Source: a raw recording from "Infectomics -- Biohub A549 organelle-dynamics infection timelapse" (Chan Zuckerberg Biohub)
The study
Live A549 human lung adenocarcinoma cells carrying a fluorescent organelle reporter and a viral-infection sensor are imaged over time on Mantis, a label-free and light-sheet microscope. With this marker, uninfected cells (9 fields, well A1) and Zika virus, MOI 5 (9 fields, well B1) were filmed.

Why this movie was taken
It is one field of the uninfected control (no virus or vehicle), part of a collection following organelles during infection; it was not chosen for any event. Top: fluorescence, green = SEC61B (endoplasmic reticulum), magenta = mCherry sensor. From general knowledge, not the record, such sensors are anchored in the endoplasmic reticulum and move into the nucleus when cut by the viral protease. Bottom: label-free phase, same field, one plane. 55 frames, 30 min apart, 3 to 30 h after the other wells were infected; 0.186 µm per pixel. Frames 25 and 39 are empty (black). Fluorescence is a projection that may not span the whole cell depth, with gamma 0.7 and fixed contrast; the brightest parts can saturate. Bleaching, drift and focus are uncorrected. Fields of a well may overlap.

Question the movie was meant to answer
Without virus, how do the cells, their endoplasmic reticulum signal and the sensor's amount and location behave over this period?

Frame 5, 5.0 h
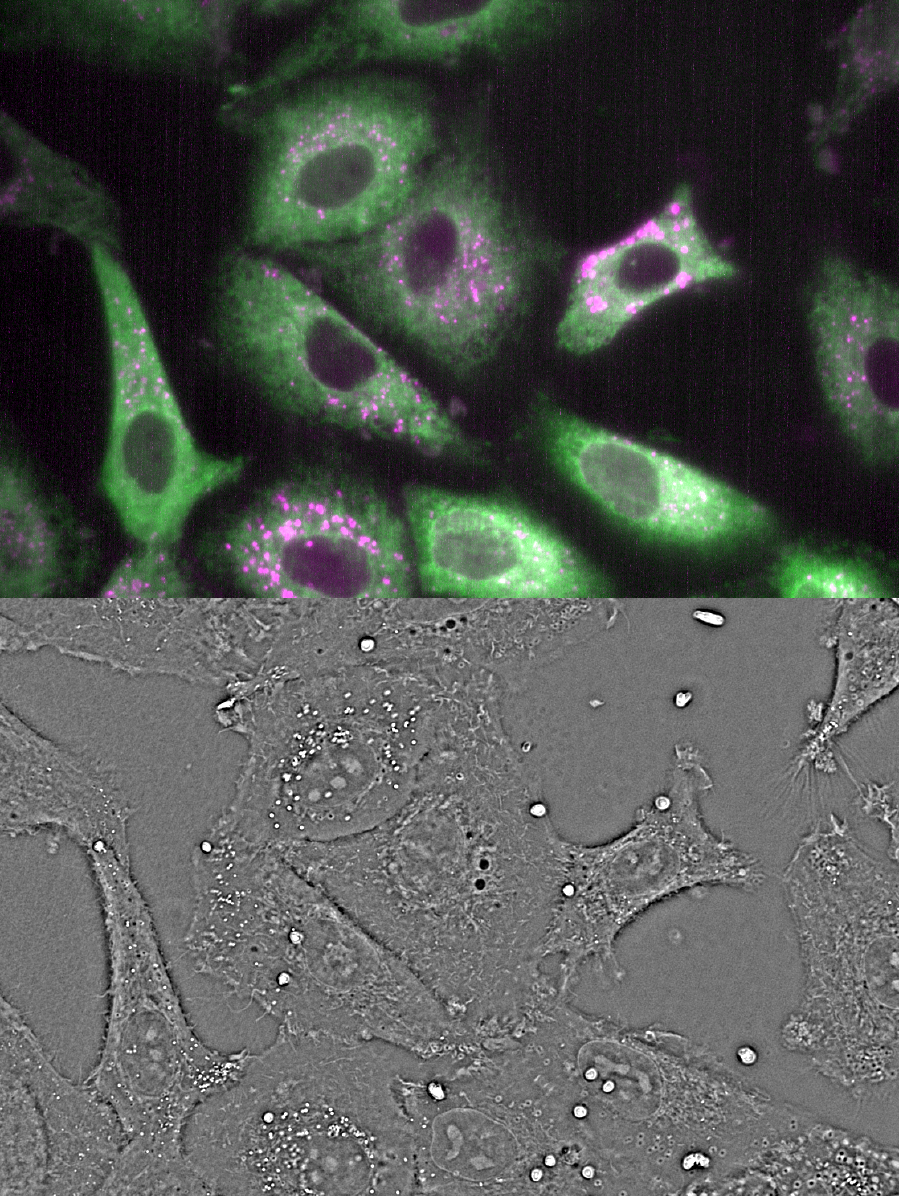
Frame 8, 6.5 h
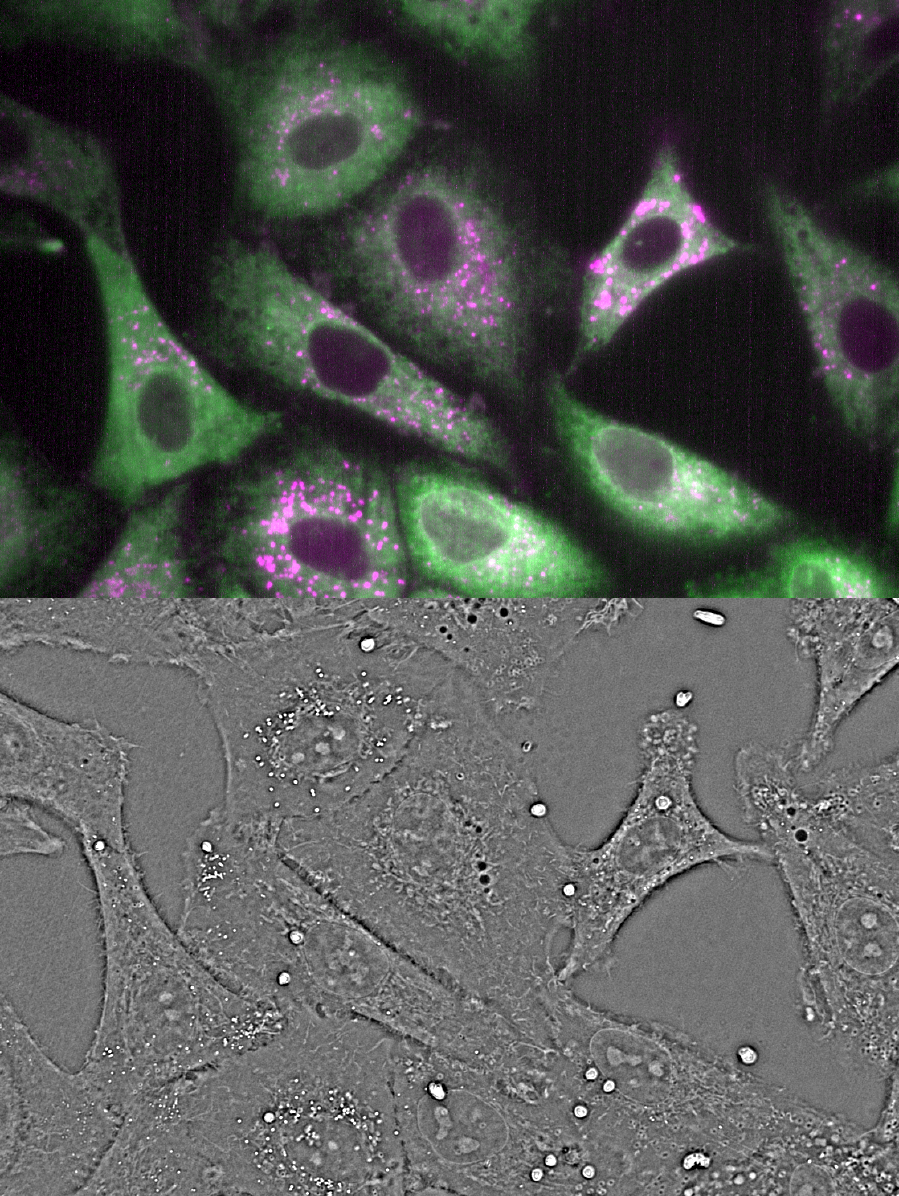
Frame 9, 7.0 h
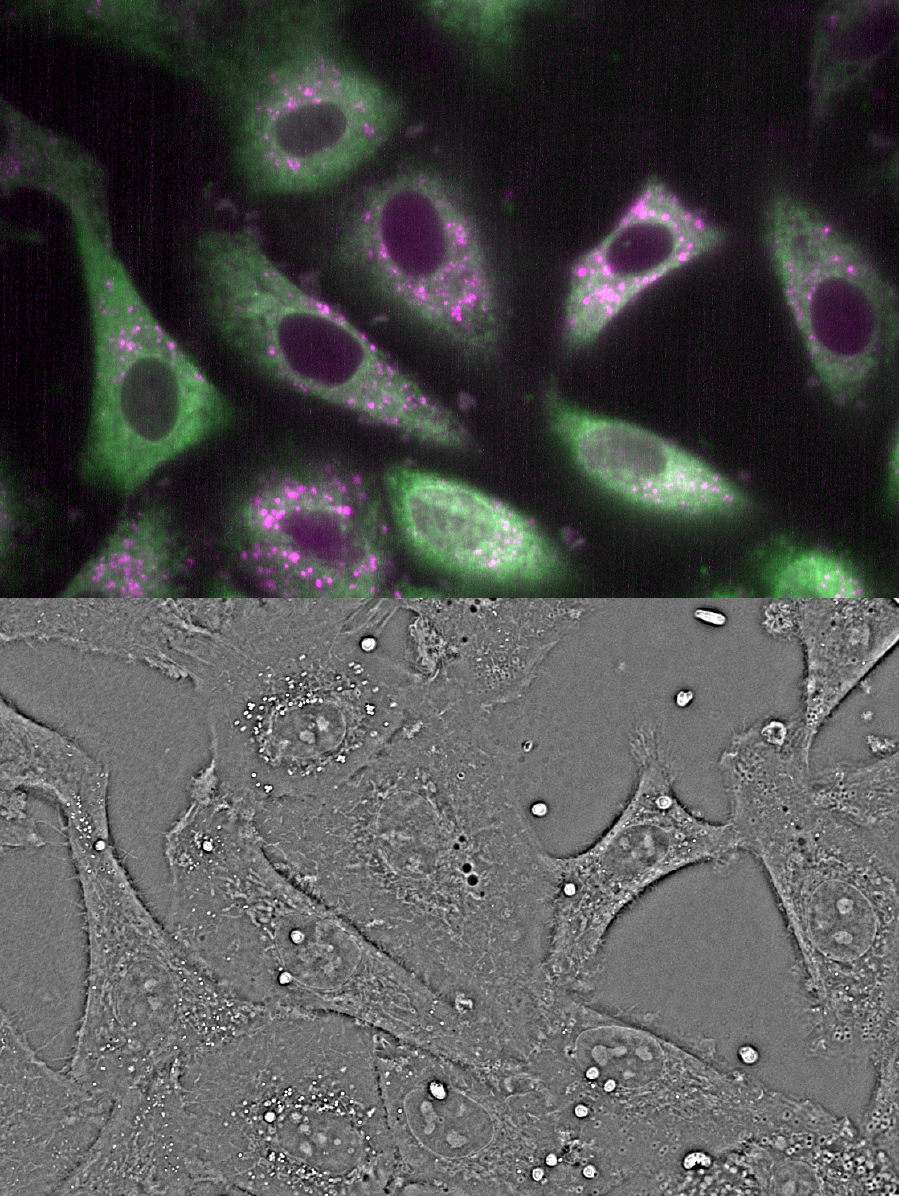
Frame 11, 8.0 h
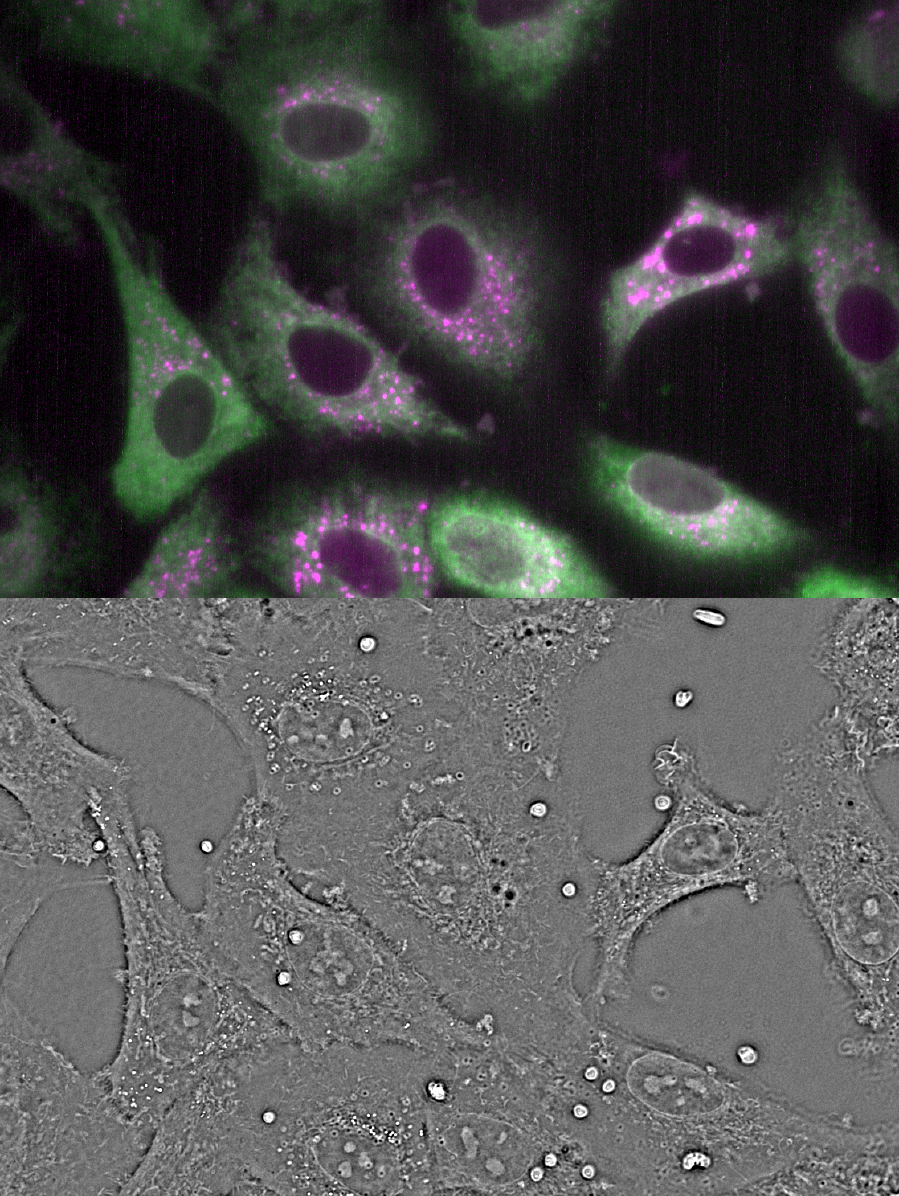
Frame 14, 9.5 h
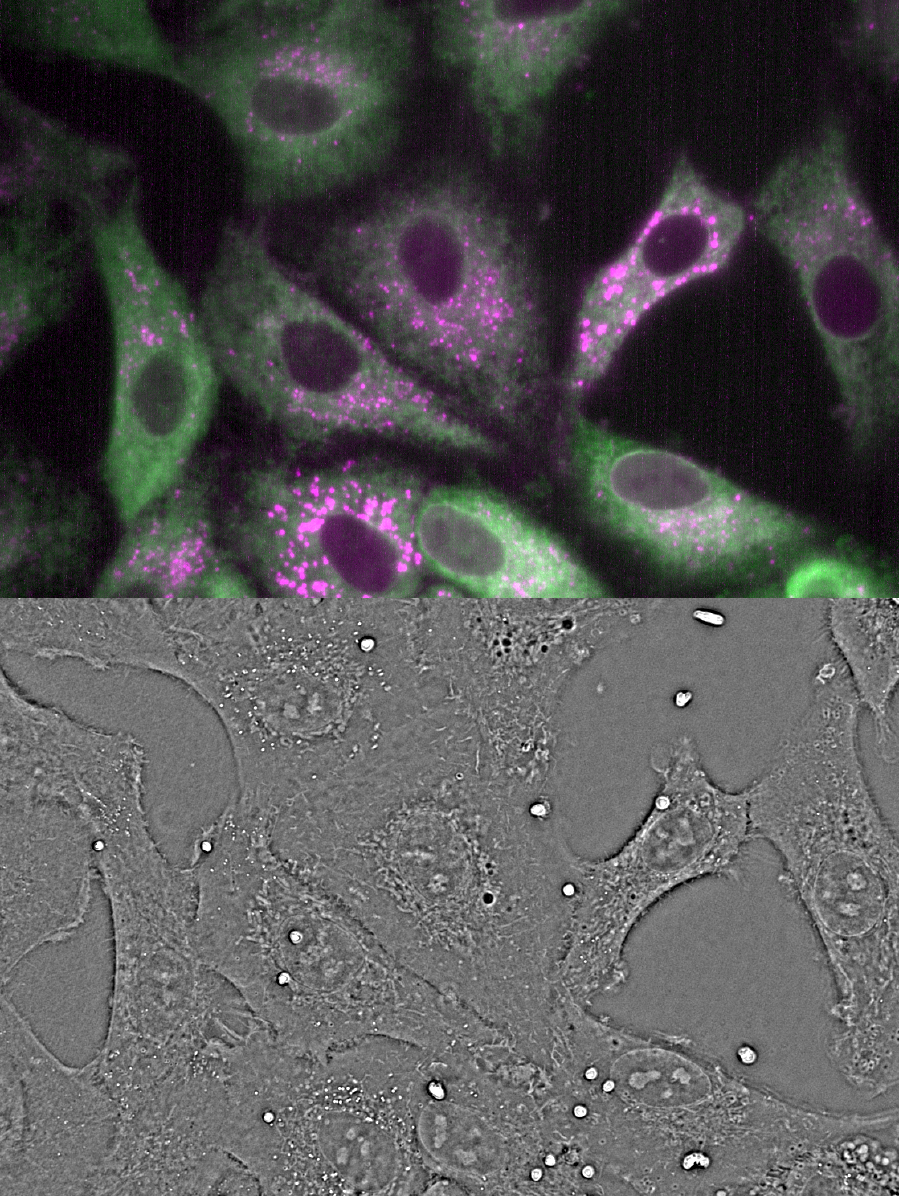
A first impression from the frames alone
A sensor spot stays with one nucleus for about a day and brightens late. Frames: a weak sensor spot appears inside the nuclear outline by 5.0 to 6.5 h and can be traced at intervals (for example 10.5, 11, 13, 17.5 h). It is much brighter from 24.5 h, persists to 29 h, and is not distinct at 30 h. It keeps its side of the nucleus while cytoplasmic sensor bodies rearrange and the cell turns and reshapes. By contrast, two puncta over the lower coarse-puncta cell's nucleus at 3.0 h have gone by 3.5 h, as passing bodies would. Little SEC61B matches the spot. Inference: an intranuclear sensor body, or a lysosome trapped in a nuclear pocket. An uninfected reporter cell carrying this could confuse automated scoring of nuclear sensor.

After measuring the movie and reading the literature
Long-lived ER-marked dot in an uninfected nucleus
In one uninfected cell, a dot seen within the nuclear outline keeps nearly the same place for about a day and carries endoplasmic reticulum marker as well as the sensor; late on it becomes rich in sensor, which would fit a fold of the nuclear envelope visited by a vesicle, although its depth was not measured.

What cannot be tested comes first: these movies are projections, so the depth of the dot, its membranes and the identity of any vesicle are unknown. The main claim rests on one cell.

In uninfected A549 cells the flavivirus sensor should stay on endoplasmic reticulum (ER) membrane. The first reader saw a sensor dot living in one nucleus for a day, brightening late, with little SEC61B. The dot is real and keeps its place. The statement about SEC61B is wrong, and that changes the biology.

Sensor and SEC61B peaks coincide in 36 of 51 measured frames between 5 and 29 h. Position relative to the nuclear centre varies by a few pixels while the nucleus travels over 100. Early on SEC61B is the clearer channel, and the median amplitudes are equal, as expected of ER membrane carrying both proteins and not of a membrane-free sensor aggregate. Against this, frame 3 shows sensor without SEC61B, and no clear spot is seen in frames 37, 40 and 41, so unbroken persistence is inferred.

From frame 43 the median sensor amplitude is about ten times higher while SEC61B rises modestly, taking the ratio from 1.1 to 5.9. Sensor falls to 0.11 in frame 51 and returns to 0.52 in frame 53. SEC61B also halves in frame 50 but is back by frame 51, and the two channels correlate (r = 0.73), so focus may contribute. Cytoplasmic sensor bodies carry little SEC61B excess, arguing against bleed-through, though some of the faint early sensor could be bleed-through from SEC61B. I infer an ER-marked site joined late by a sensor-rich body, perhaps a late endosome or lysosome; mCherry stays fluorescent in lysosomes.

One further nucleus, in one of three other control fields, has two SEC61B dots in 12 of 12 frames over 5.5 h, with a sensor body bright beside one in four. No match was found in the Zika field, but the scan recovered the known cell in only 5 of 18 frames, so this says nothing about infection.

The pattern fits the nucleoplasmic reticulum. Such folds are known to be stable in interphase, and PMC5362417 reports late endosomes and ER marker in them, often near nucleoli, in 35-45% of unstimulated cells of three types. What is left as new is only a long track in one A549 cell.

Could the projection have produced it? Not the coincidence or the fixed place, but the impression of being inside the nucleus could come from a surface groove, which I put at about 30%. Raw z-stacks would decide. Interest is modest.

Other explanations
(1) Groove or ER patch on the upper or lower nuclear surface, holding a body outside the nucleus: about 30%. For: the movie is a projection without z data, and at 29.5-30 h cytoplasmic bodies lie beside the site. Against, indirectly: fixed place, 2.6 µm inside the outline, dark nucleus around it. Not excluded.
(2) Membrane-free intranuclear sensor body (nucleolar, PML, aggregate): about 3%. Against: SEC61B coincides, ratio near 1 early. For: frame 3 has sensor alone.
(3) Successive cytoplasmic bodies passing over: unlikely for the early SEC61B site; possible for the late sensor. Sensor-only spots over other nuclei, such as field_A_1_001001 frames 40-55, show such bodies exist, and some last for hours.
(4) Bleed-through: about 2% as the whole cause. Sensor into SEC61B: cytoplasmic puncta of mean sensor 0.30-0.35 in five frames carry only 0.006-0.024 SEC61B excess (n 16-27 each), against 0.054-0.097 at the spot; this control is imperfect, since a vesicle can displace bright ER. SEC61B into sensor: a dot in field_A_1_000001 has sensor/SEC61B 0.39 at frame 52, bounding it below the median 1.06 here, but part of the weak sensor in frames 5-8 (ratio 0.57-0.7) could be bleed-through.
(5) Focus changing one constant object: could explain the drop in frames 50-51 in part, but not readily the sixfold change in ratio.
(6) Protease-like cleavage: not supported; infected nuclei fill diffusely.

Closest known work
NEAREST: PMC5362417 (Rappa 2017, Oncotarget; passages opened): Rab7+ late endosomes inside nuclear envelope invaginations in MSC, FEMX-I and MDA cells, without added vesicles in about 35-45% of cells, often near nucleoli, ER luminal marker colocalising, also seen in live cells. Same: ER-marked site with a vesicle. Differs: cell type, identified markers and 3D; the passages read give no day-long track. Left as new: only a long track in one A549 cell.
PMC9243388 (review; passages opened): long-term GFP-lamin imaging (Broers 1999) showed invaginations highly stable in interphase; nucleolar contact and late endosomes reported. So persistence itself is known.
PMC7563309 (review; passages opened): late endosome movement in invaginations is dynamic by time-lapse; VAP-A marks the membrane.
PMC8363911, PMC10415338, PMC12224920 (VOR complex; openings only).
PMC3931630 (passages opened): mCherry stays fluorescent in lysosomes.
PMC9640912 (passages opened): ER-anchored flavivirus reporter, no nuclear translocation in mock cells; no nuclear dots in the passages read.
PMC13399571 (passages opened): nuclear mCherry linked to autolysosomes in HeLa and HepG2; a different pattern.

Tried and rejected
First segmentation lost the nucleus after frame 24; redone with hand-placed seeds, which still failed in frame 48. A first five-movie scan returned nothing and was replaced by a lighter one with low sensitivity, so its negatives are not used. A nucleolar link is only suggestive: the phase percentile is 0.57-0.85 in most late frames. Most sensor-only scan hits lack SEC61B and are not counted as repeats. My earlier statement that SEC61B 'stays' while sensor falls was too wide: it holds for frame 51, not frame 50. Not run: a fit in rotating nuclear coordinates, and a check of raw peak saturation, which would make the late sensor ratio a lower limit.

